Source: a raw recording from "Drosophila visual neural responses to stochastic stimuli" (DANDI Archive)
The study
The authors altered ion channel expression in single cell types of the fly motion-detection circuit, and asked how the timing of excitatory and inhibitory inputs sets the speed tuning of motion detection. T4 cells (light edges) receive excitation from Mi1 and Tm3 and inhibition from Mi4 and CT1.

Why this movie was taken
It is one of many recordings, collected to measure response dynamics of identified neurons with and without channel manipulation. This is a female control fly (Mi1_ArcLD, no manipulation listed); other flies in the set express the sodium channel NaChBac in Mi1. Mi1 neurons in the optic lobe of the living fly carry the voltage indicator ArcLight, which dims slightly on depolarisation. Single panel, two-photon fluorescence, 930 nm excitation. The clip is an arbitrary 59.69 s excerpt (raw frames 1863-2642 of 8497), 4 raw frames averaged per movie frame, about 0.31 s apart at the stated 13 Hz (a header says 3 Hz, taken as an error). Visual stimuli were used in the session, but what was shown during this clip is not stored. Frames appear already motion-corrected, so black margins and jumps may occur; 1 px smoothing, fixed contrast, enlarged 2x, scale not recorded. Bleaching is uncorrected. Horizontal stripes or uniform flicker are probably stray stimulus light. Voltage signals may be too small to see.

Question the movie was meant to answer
How does the membrane voltage of Mi1 neurons vary over time during visual stimulation in an unmanipulated fly, and is any change visible in this raw clip?

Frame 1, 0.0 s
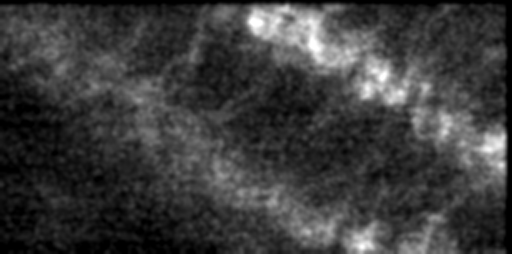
Mi1 neurons, about one per column of the medulla, carry light-increment signals toward the fly's motion detectors. From other work, the photoreceptor-driven neuron L1 releases glutamate in darkness and less in light, and glutamate-gated chloride channels (GluClα) turn this into a light-ON response. The switch is not made at one synapse: removing GluClα from single cell types below L1 spares their ON responses, and GABA receptors contribute (PMC6845231). Mi1 then depolarises, mostly in a graded way, and excites T4 dendrites in layer M10. T4 compares this input with Tm3 excitation and delayed inhibition from Mi4 and CT1, so Mi1's voltage time course helps set the preferred speed. This control fly provides the unmanipulated time course, against which flies expressing NaChBac in Mi1 can be compared.

Here the Mi1 arbors form two roughly parallel bands, as expected for a neuron that branches in separate medulla layers (M1, M5 and M9/10). Thin, faint processes in the darker gap are probably Mi1 neurites linking layers. The brighter band breaks into clumps, probably the terminals or branches of neighbouring columns, but I cannot assign either band to a layer with confidence.

The neurons' voltage cannot be read from one frame: ArcLight brightness here mainly reflects how much labelled membrane lies in focus, so the brighter band need not be more hyperpolarised. Depolarisation would appear as a slight dimming over time, and averaging over 0.31 s would blunt fast responses.

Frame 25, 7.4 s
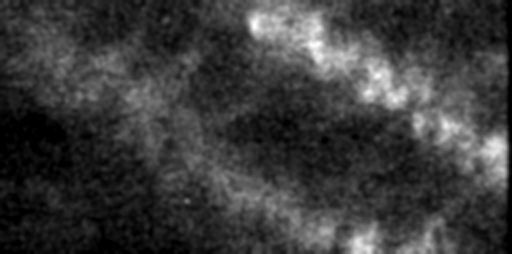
The Mi1 neurons show no voltage change I can distinguish over these 7.4 s: neither band dims in a sustained or coordinated way, and the bright columnar clumps keep their places and rank order. This does not mean the cells were silent. ArcLight typically changes by only a few percent, and graded, column-by-column responses lasting a fraction of a second could be lost in noise of this size.

What varies most is which neurites lie in focus. A thin process from the dimmer band toward the brighter one is clearest around 3.7-6.2 s, which strengthens the earlier reading that Mi1 neurites span the layers. Another process, near the start of the bright band, fades to a smudge by 7.4 s as nearby texture also changes. Depolarisation would dim a neurite without rearranging its surroundings, so the brain probably shifted slightly in depth, perhaps through the fly's own movements. Local brightness changes in single clumps therefore cannot be taken as Mi1 voltage.

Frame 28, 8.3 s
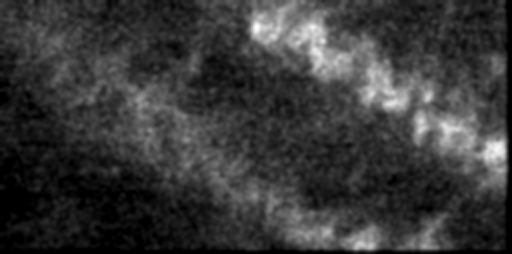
The Mi1 neurons dim together over this 0.9 s, but movement rather than voltage is the likelier cause. The bright band loses about 5% between 7.4 and 8.3 s, mostly in its first three clumps, and the dimmer band weakens slightly too. In the last frame a dark margin appears at the lower edge, which shows that the brain has shifted within the plane. The clumps also change shape and sharpness: in one mid-band clump, a compact spot stands out at 7.7 s, then softens by 8.3 s as the neighbouring branches take on a different outline. Depolarisation should dim ArcLight along the labelled membrane without redrawing the arbor. Real remodelling of a Mi1 arbor in under a second is also implausible, so a small brain movement bringing different branches into focus is more likely, with photon noise adding to it.

A faint process runs from the dimmer band's far end toward the bright one, clearest at 7.7-8.0 s, adding support for Mi1 neurites linking the layers. A shared depolarisation of a few percent could be mixed into this dimming and cannot be separated from it.

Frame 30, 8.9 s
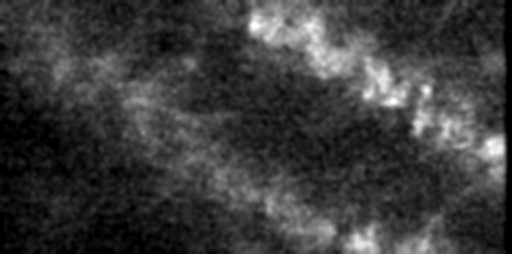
The Mi1 neurons of the bright band brighten again by about 5% over this 0.6 s, undoing the dimming up to 8.3 s. The lower dark margin disappears at the same time, so the band probably recovered because the brain moved partly back rather than because the cells repolarised. Arbor outlines agree: a compact spot and the elongated branch beside it look separate at 8.3 s but joined by a thin bridge at 8.6 and 8.9 s, and the spot itself brightens by more than half. The neighbouring clump changes from a broad patch into finer strands. Meanwhile, haze in the gap between layers fades. A voltage change would alter membrane in place by a few percent, so sharpening, brightening and dimming side by side fit a shift in depth better.

A thin process from the far end of the dimmer band now reaches faintly toward the bright band, further supporting neurites that link layers. Another lies beyond the bright band, perhaps a Mi1 neurite continuing toward another layer or its cell body.

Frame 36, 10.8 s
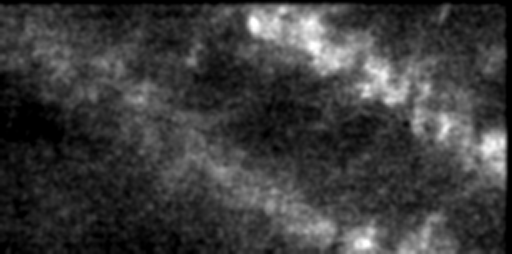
The Mi1 neurons still give no voltage change I can separate from movement, although parts of their arbors change in opposite directions over these 1.9 s. In the bright band, the compact spot and the elongated branch beside it fade, most clearly after 9.5 s. Over the same period the next clump gathers into a bright streak by 10.8 s, and the clump at the band's end lengthens and brightens. Neighbouring columns can see different light, so opposite voltage changes are possible in principle. However, the spot's loss looks larger than the few percent typical of ArcLight, and outlines change too. A slow drift in depth is more likely, and the new upper margin shows in-plane movement as well.

The process from the dimmer band's far end runs across most of the gap toward the bright band's end at 9.2-10.2 s, then weakens. This adds to the support for Mi1 neurites linking layers, with the weakening probably reflecting loss of focus.

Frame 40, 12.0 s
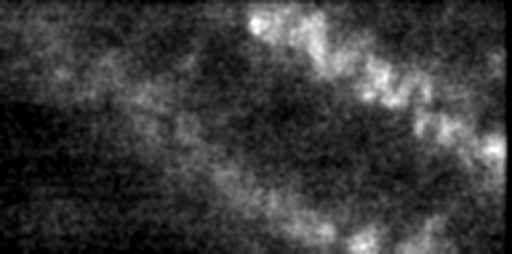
The Mi1 neurons of the bright band rise slightly to 11.1 s and then dim by about 7% to 12.0 s. The first clump and the band's end fall together, which a shared depolarisation could produce, but the upper margin disappears in the last frame and outlines change as well, so movement is the likelier cause. The bright streak in the outer part of the bright band broadens into a softer patch after 11.1 s, while the next clump gains an arched branch, distinct at 11.4 s and still visible at 12.0 s. New contours beside fading ones suggest different branches entering focus, as before.

The process linking the dimmer band's far end to the bright band returns at 11.1 s, is clearest at 11.4 s and is nearly lost by 12.0 s. This repeated appearance supports a stable Mi1 neurite moving through focus.

At 12.0 s the dimmer band looks weaker and patchier, which could suggest depolarisation. But the unlabelled tissue beside it darkens along many of the same scan lines, with faint horizontal striping. A change in stray light is therefore more likely there, although a small voltage contribution cannot be excluded.

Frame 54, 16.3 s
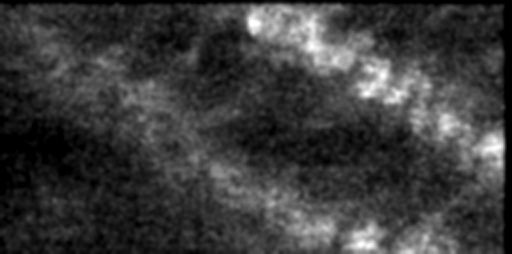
The Mi1 neurons of the bright band stay about 3-5% dim until about 13 s and recover by 14.2 s. An upper margin returns at 14.2 s, so the recovery probably came with a change in brain position and not with repolarisation. The weakening of the dimmer band at 12.0 s does not develop into a sustained dimming either, which argues against a prolonged depolarisation there, though a brief one remains possible. At 16.3 s the gap between layers and the unlabelled tissue beyond the dimmer band darken along the same scan lines, which suggests changing stray light rather than Mi1 voltage.

In the bright band, the arched branch stands out at 12.6 s and is softer from 14.8 s, while the clump at the band's end is compact at first and broader from about 14.2 s. The upper margin persists from 14.2 s, so the brain probably settled in a slightly different position, bringing other Mi1 branches into focus.

The process from the dimmer band's far end is again traceable toward the bright band at 13.5-14.2 s and faint afterwards, consistent with the same stable neurite.

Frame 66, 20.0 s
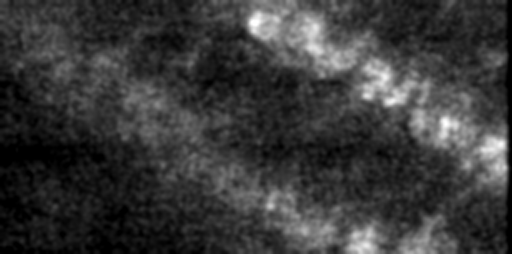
The Mi1 neurons hold a steady brightness until 19.1 s, and then the first three clumps of the bright band begin to dim together, by about 5% by 20.0 s. The outer and end clumps do not follow. Neighbouring columns could be depolarising, but the upper margin disappears at 19.4 s, as the dimming starts, so a change in brain position is the likelier cause. Up to 19.1 s a prolonged depolarisation of several columns at once is unlikely, though small or brief responses could be missed.

Arbor outlines change late. The clump at the band's end is compact until about 18.8 s, then broader. At 20.0 s the clump at the band's start has a bright rim around a dimmer centre and a darker gap separating it from its neighbour. ArcLight sits in membrane, so the rim could be branches around an unlabelled core, but one noisy frame cannot establish that. The loss of the upper margin shows that the settled position I suggested earlier was temporary.

The process linking the dimmer band's far end to the bright band is clear at 16.9-17.5 s and again at 19.4 s, as expected for a stable Mi1 neurite passing through focus.

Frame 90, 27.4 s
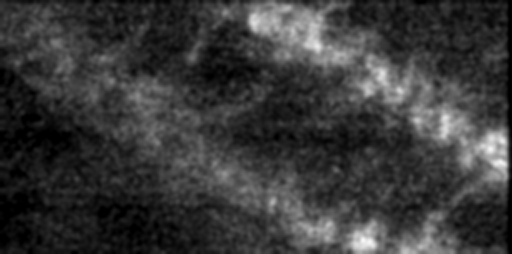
The Mi1 arbors in the bright band dim progressively through these 7.4 s. By 27.4 s the first three clumps have lost about 16-20% relative to the first 18 s, while the outer clump has lost only about 2%, the end clump is about 5% brighter and the dimmer band has barely changed. Bleaching or falling excitation light would not spare part of the band. In cultured cells ArcLight loses 30-40% for a 100 mV depolarisation (PMC4242678), so a voltage cause would need roughly 40-60 mV held for seconds, and the same cells' arbors in the other layer should dim too. The beginning of the band has more probably tilted or slid out of focus; a few percent of depolarisation could hide within it.

The linking neurites stay in view. The process from the dimmer band's far end reaches the bright band's end by 22.5 s, stays traceable to 24.9 s, weakens at 26.2 s and is clear again at 27.4 s. A second process becomes distinct near the start of the bright band, and a fainter one enters the gap from the middle of the dimmer band after 24.9 s. Several separate neurites running in similar directions fit an array of columnar Mi1 cells, though none but the first can be followed from band to band.

The rim around the first clump at 20.0 s did not persist, which weakens my suggestion of an unlabelled core there.

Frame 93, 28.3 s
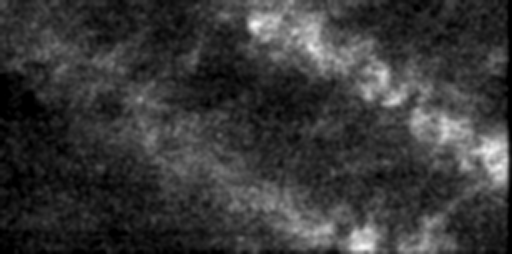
The Mi1 arbors in the bright band stay dim over this 0.9 s, continuing the slow decline, and nothing in the step to 28.3 s can be assigned to voltage. Three thin neurites in the gap between layers weaken together at 28.0 s: the one at the bright band's end, the one near the band's start and the fainter one from the middle of the dimmer band. The first is partly back by 28.3 s, and only the last is hard to trace. The dimmer band also looks somewhat weaker by 28.3 s. A shared depolarisation would dim ArcLight in all of these, but fine processes losing a quarter or more of their contrast within 0.3 s takes far more than a few percent, so they have probably slipped partly out of focus.

The bright band supports this. Its mid-band clump goes from a compact spot at 27.7 s to a hooked outline with a curved branch below, while the streak in the next clump spreads by 28.3 s. Darker gaps now separate these clumps more clearly, as expected if they are arbors of neighbouring columns, though single-cell boundaries remain unresolved.

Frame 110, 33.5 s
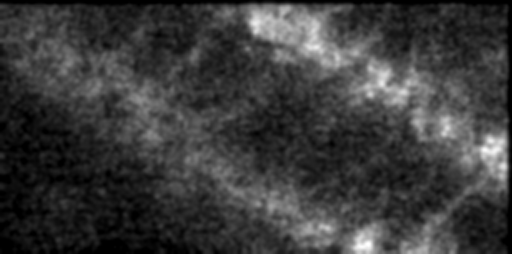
The Mi1 arbors in the bright band reach their dimmest at about 29.5-30.5 s, with the first three clumps roughly 20% below their early level, and partly recover by 33.5 s. The dimmer band briefly loses about 8% at the same time. A margin lies at the lower edge from 29.2 to 30.1 s, and an upper one replaces it during the recovery, so the brain was displaced while both layers were dim. Bleaching cannot reverse, and a 20% loss is too large for a plausible graded Mi1 response, so focus is the likelier cause. A smaller shared depolarisation cannot be excluded.

The fine neurites that weakened at 28.0 s are seen again. The one joining the dimmer band's far end to the bright band is traceable at 30.2 s, clear at 31.7 s, weaker at 32.6 s and clear again at 33.5 s. The one near the bright band's start reappears at 30.8-31.7 s and again at 33.5 s.

In the outer part of the bright band, one clump is a broad patch until about 30.8 s, then looks sparser, with two spots separated by a darker gap by 32.6-33.5 s. Local depolarisation could dim the clump, but it would not redraw the arbor, so a different depth through the same branches is likelier.

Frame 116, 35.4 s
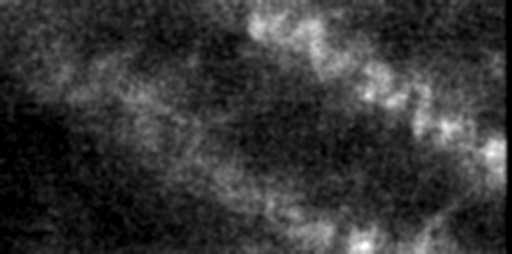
The Mi1 neurons still give no voltage response I can separate from movement, and the main change comes in one abrupt step at the end. Until 35.1 s the bright band's clumps keep roughly the same outlines. At 35.4 s the band as a whole dims by about 5% in a single frame, the first clump is divided into separate patches, the end clump is more compact, and a narrow branch stands out between the mid-band and outer clumps. Depolarisation could dim the band, but would not reveal a new branch in the same 0.3 s. The upper margin shrinks from about 34 s and is gone by 35.1 s, and the side margin widens at 35.4 s, so the brain probably jumped, putting a different slice of the arbors in focus.

The neurite near the bright band's start is clearest at 34.5-34.8 s and much weaker by 35.4 s, while a curved process from the middle of the dimmer band enters the gap at 34.5 s and then fades. The neurite at the far end weakens at 35.1 s but remains partly traceable, as expected for fixed Mi1 processes crossing the focal plane at different angles.

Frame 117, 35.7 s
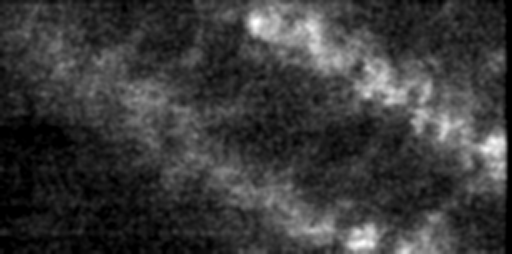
The Mi1 neurons still show no voltage response I can separate from movement over this 0.3 s. The first clump of the bright band, dimmer at 35.4 s, regains a compact bright spot. A brief depolarisation ending could let ArcLight recover this way, but arbors elsewhere in the band change shape in the same frame. The narrow branch between the mid-band and outer clumps splits into an upper and a lower piece, and the outer clump changes from a compact spot into a forked streak. Voltage would not redraw branches, so the brain probably moved again after the jump at 35.4 s. What I called one branch may therefore be two neurites, or one that bends through the focal plane.

The neurite linking the dimmer band's far end to the bright band, distinct at 35.4 s, is almost lost across the gap, leaving a broader patch at its base. Such a large loss fits a fine process leaving focus better than ArcLight's usual change of a few percent.

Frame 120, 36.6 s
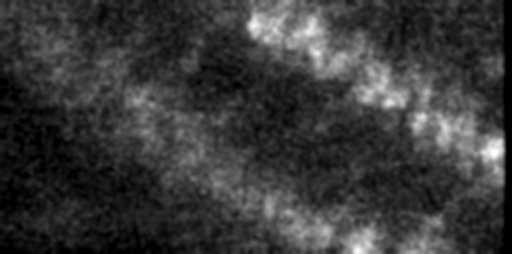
The Mi1 neurons still show no voltage response I can separate from movement over these 0.9 s. The outer clump of the bright band changes from a forked streak to an arch at 36.0 s, a loop around a dimmer centre at 36.3 s, then a streak beside a diffuse patch at 36.6 s. ArcLight reports voltage in membrane already present, so depolarisation could dim this arbor but not redraw it twice. A changing focal plane is likelier, and the slightly wider side margin shows the brain also moved within the plane.

The loop recalls the rim seen in the first clump at 20.0 s. It could be Mi1 branches surrounding other, unlabelled neurites of the column, but it is just as brief, so this remains a guess.

The neurite from the dimmer band's far end, almost lost at 35.7 s, is faintly traceable toward the bright band again from 36.0 s, supporting a temporary loss of focus.

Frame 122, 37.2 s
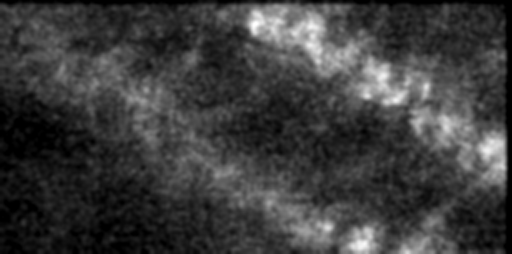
The Mi1 arbors across the bright band brighten by about 10% over this 0.6 s, but movement explains this better than hyperpolarisation. The first three clumps and the end clump rise together as an upper margin appears at 37.2 s. Outlines also change: beside the mid-band clump, a diffuse patch resolves into a compact spot at 36.9 s and a short upright branch at 37.2 s, while the end clump becomes broader and less sharply peaked. ArcLight brightens when cells hyperpolarise, but that would not draw a new branch, so a shift in brain position that brings more membrane into focus is likelier.

The neurite from the dimmer band's far end strengthens at 36.9 s and can be followed almost to the bright band's end by 37.2 s, again fitting a stable Mi1 process returning to focus. The one near the bright band's start briefly shows a curved path to the dimmer band at 36.9 s, then partly fades. This is the best evidence so far that it joins the dimmer band, though its connection to the bright band remains unseen.

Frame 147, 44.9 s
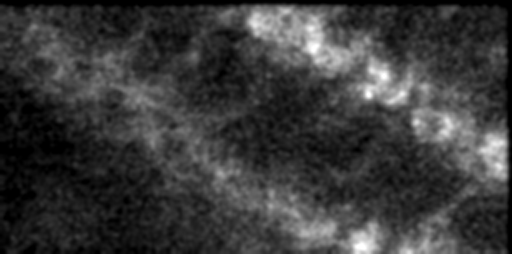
The Mi1 arbors in the bright band keep close to their early brightness over these 7.7 s: they dip by about 5-8% around 38-39 s, return fully by about 43 s and slip a few percent by 44.9 s, while the dimmer band is slightly brighter than at the start. The full return after the minimum near 30 s confirms that the earlier loss was not bleaching. There is no lasting shared dimming here, but brief responses of a few percent could be missed.

The outer clump is more informative about anatomy. Two bright patches flank a darker gap through 43.7 s, then join above and below into a ring by 44.9 s. Averaged over several seconds of this interval, the arbor also surrounds a dim core, although its lower rim is only about 10% brighter than the core. The loop at 36.3 s lay beyond the bright streak, nearer the band's end, so it was a different arrangement. Mi1 branches around unlabelled neurites of the column are therefore plausible, though the core's contents are unseen. The end clump is compact at 39.7 s and longer afterwards, probably from a small change of focus.

The neurite from the dimmer band's far end stays traceable, most clearly at 39.7 s and again at 43.7-44.9 s. The curved process from the middle of the dimmer band returns at 38.5 and 43.7 s, so it too is probably a stable neurite.

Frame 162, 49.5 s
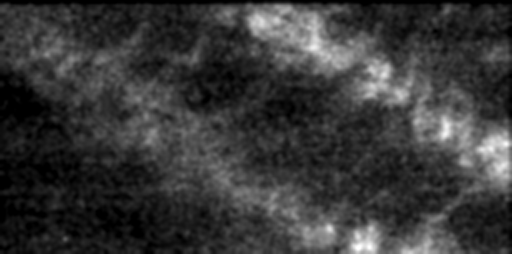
The Mi1 arbors in the bright band begin a second slow decline over these 4.6 s. The first three clumps, within about 8% of their early level around 45-46 s, are 13-17% below it by 49.5 s, while the outer and end clumps and the dimmer band hardly change. The same part of the band faded before 30 s and then recovered, so the same tilt or slide out of focus is the likelier cause, and a voltage contribution of a few percent cannot be separated from it. The dimmer band looks slightly patchier at 49.5 s, but its streaks follow the same scan lines as the unlabelled tissue beside it, so changing stray light explains them better than depolarisation.

In the outer clump, the ring seen at 44.9 s does not stay closed in single frames. Its two sides blur at 46.5 s, separate again by 47.4 s, and end as a bright upright streak beside a fainter patch. Averaged over the interval, however, the dim core remains surrounded, with a weak lower rim, so noise and focus probably account for much of this opening and closing.

The neurite from the dimmer band's far end is sharp to the bright band at 46.5 s, blurred at 48.0 s and clear again, slightly bent, at 49.5 s. The one near the bright band's start stays distinct at 48.0 s, so the two fade independently. Fixed processes crossing the focal plane at different depths or angles would do this, whereas a common loss of light would not.

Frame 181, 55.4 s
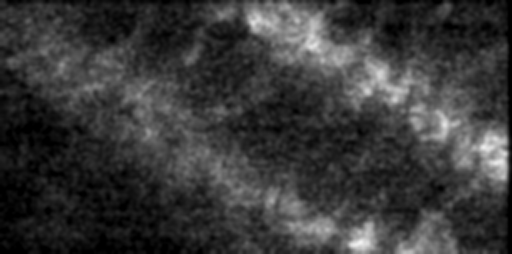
The Mi1 arbors at the beginning of the bright band settle at a dim level, about 16-21% below the first 18 s, reached mostly by 50.5 s. The outer clump is down only about 7% and the end clump and dimmer band are near their early levels, so this still looks like part of the band leaving focus more than a shared voltage change.

Movement also reveals more arbor structure. At 50.5 s a winding branch runs from beside the mid-band clump into the outer clump, where it curves like a hook. The clump then returns to two bright patches, blurs by 53.5-54.5 s, and at 55.4 s shows a curved rim with a short side twig. The 50.5 s view shares the narrow branch seen at 35.4 s, so the brain may have passed through a similar position, whereas the 55.4 s view matches neither. The winding path favours one bending neurite over the two I considered at 35.7 s, though which cell owns it is unclear.

The neurite near the bright band's start now curves up almost to that band, supporting its missing connection. The far-end neurite stays traceable through 54.5 s, then weakens, again as if leaving focus.

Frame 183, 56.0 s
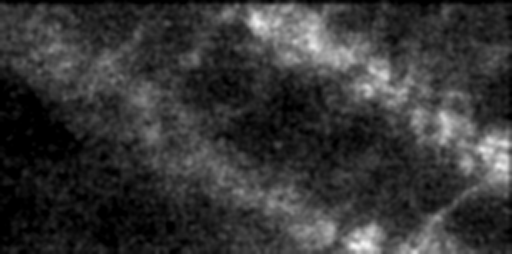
The Mi1 neurons still show no voltage response I can separate from movement over this 0.6 s. The far-end neurite, faint at 55.4 s, reappears at 55.7 s and by 56.0 s runs as a sharp, continuous process from the dimmer band to the bright band's end clump. Hyperpolarisation would brighten ArcLight, but only by a few percent, so a stable Mi1 neurite returning to focus fits far better. The neurite near the bright band's start weakens meanwhile, and a thin process near the dimmer band's start becomes clearer, as expected if fixed neurites cross the focal plane differently.

The outer clump's curved rim and side twig give way to an upright streak beside a fainter patch, the two-sided layout seen before. The side margin goes as an upper one appears, again linking arbor outline to brain position. Gap and unlabelled tissue darken along the same scan lines at 56.0 s, probably from changing stray light.

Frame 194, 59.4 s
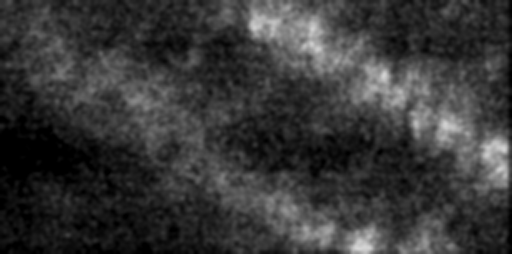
The Mi1 neurons show no readable voltage response to the end of the clip. From 56.0 to 58.8 s the arbors mostly keep their layout, with the outer clump's upright streak beside a fainter patch, although the upper margin comes and goes. In this steadier window neither band dims progressively: the first three clumps of the bright band stay about 16-21% below their early level. That argues against a further sustained depolarisation but not brief responses of a few percent.

By 59.4 s the upper margin is gone and the frame is the most smeared of the clip, so the brain probably moved while it was being averaged. The bright band dims by about 5% between 58.8 and 59.4 s, including its end clump, the first clump is patchier, and a dark gap splits the outer clump's two sides. The far-end neurite, clear at 58.2 s and still traceable at 59.1 s, is lost, and the one near the bright band's start weakens. Much of this resembles 35.4 s, supporting fixed branches re-exposed by movement, although the far-end neurite was visible then, so the focal planes probably differ.

This raw clip therefore reveals Mi1 anatomy, not its voltage time course; stimulus-aligned averaging would probably be needed.

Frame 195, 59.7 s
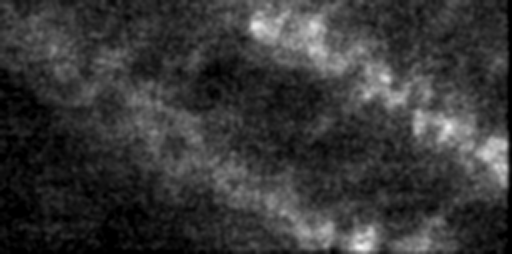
The Mi1 neurons show no readable voltage response in this last 0.3 s. The gap between layers darkens next to the middle of the dimmer band, making that band's edge look sharper. The gap lacks dense Mi1 membrane, though, and the unlabelled tissue on the band's other side darkens along some of the same scan lines, while gap tissue farther along brightens slightly. Stray light changing during the scan is therefore likelier than depolarisation, with some change in out-of-focus haze possible.

The bright band's clumps keep their positions, order and overall brightness but look sharper than in the smeared frame before. A narrow side margin now appears, so the brain has probably shifted a little further within the plane and stopped moving so fast. The far-end neurite can barely be traced across the gap, and only a short, faint piece of the one near the bright band's start is visible, as expected if both still lie mostly out of focus. The clip's ending leaves the earlier conclusion unchanged: brief or small Mi1 responses may be present, but cannot be identified here.

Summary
Mi1 neurons relay light increments through the medulla. From other work, L1 signals with glutamate, and glutamate- and GABA-gated chloride channels together shape the ON response (PMC6845231); Mi1's graded depolarisation then excites T4 dendrites. T4 compares this excitation with Tm3 input and with inhibition from Mi4 and CT1, so Mi1 timing helps set preferred speed.

Here Mi1 arbors form two bands, probably two medulla layers, one divided into bright clumps that may be neighbouring columns. The clumps kept their positions and order, but their brightness did not stay constant. The first three clumps of the bright band held steady to 19 s, dimmed by about 20% to a minimum near 30 s, recovered by about 43 s and dimmed again by 16-21% from 46 to 51 s. The outer clump changed by less than 10%, the end clump changed little until 59 s, and the dimmer band dipped only briefly, by about 8% near 29.5 s. Brain movement probably brought different slices of fixed arbors into focus: outlines changed as image margins shifted, notably at 35.4-36.6 s and 59.4 s. Fine neurites in the gap faded and returned; one linked the bands most clearly at 33.5-34.5, 44.9 and 56.0 s. Streaky dimming of the dimmer band at 12.0 and 56.0 s extended along the same scan lines into unlabelled tissue, so stray light is likelier than depolarisation.

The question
The movie does not answer how Mi1 voltage varies during visual stimulation. Slow changes are visible, but none can be assigned to voltage. The dimming was confined to part of one layer, too large for a plausible graded response (ArcLight loses 30-40% for 100 mV in cultured cells, PMC4242678) and reversible, which excludes bleaching alone. In-plane brain position accounted for about half of the bright band's variation, although so few slow cycles cannot prove the link. Another control fly from this set showed dips of up to 20% when its brain visibly shifted. A slow voltage contribution of a few percent cannot be excluded. Fast responses are also hidden: an artificial 3% dip lasting 1 s, shared by a whole band, would usually be missed, while an 8% one would stand out. Stimulus times, correction for depth movement and averaging over repeats would be needed.

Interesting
1. The bright band dimmed twice, about 30 s apart, at its beginning and hardly at its end. A slow tilt or slide of the brain is the likeliest cause, perhaps from muscle or gut movements or changes in behavioural state, which might also alter Mi1 responses. The dimming is clear; its cause is moderately supported and the behavioural link is a guess. Filming the fly while imaging ArcLight with a voltage-insensitive reference could test both.

2. The outer clump has two bright sides around a dim core. The core was recognisable in averages throughout the clip, but its lower rim was weak and was open around 9-13 s. Mi1 branches may surround unlabelled neurites of the column. Confidence is high in the two-sided layout, moderate in a closed ring and low in what fills the core. Depth stacks of sparsely labelled Mi1, compared with electron-microscopy reconstructions, would test it.

3. Thin neurites leave the bright band on both sides, so it may be the middle Mi1 layer, M5. Mi1 may pack more membrane there, or ArcLight may reach it unevenly; depth or tissue scattering could also explain its brightness. The brightness difference is clear; the layer and the cause are uncertain. A second membrane marker and layer staining would separate these.

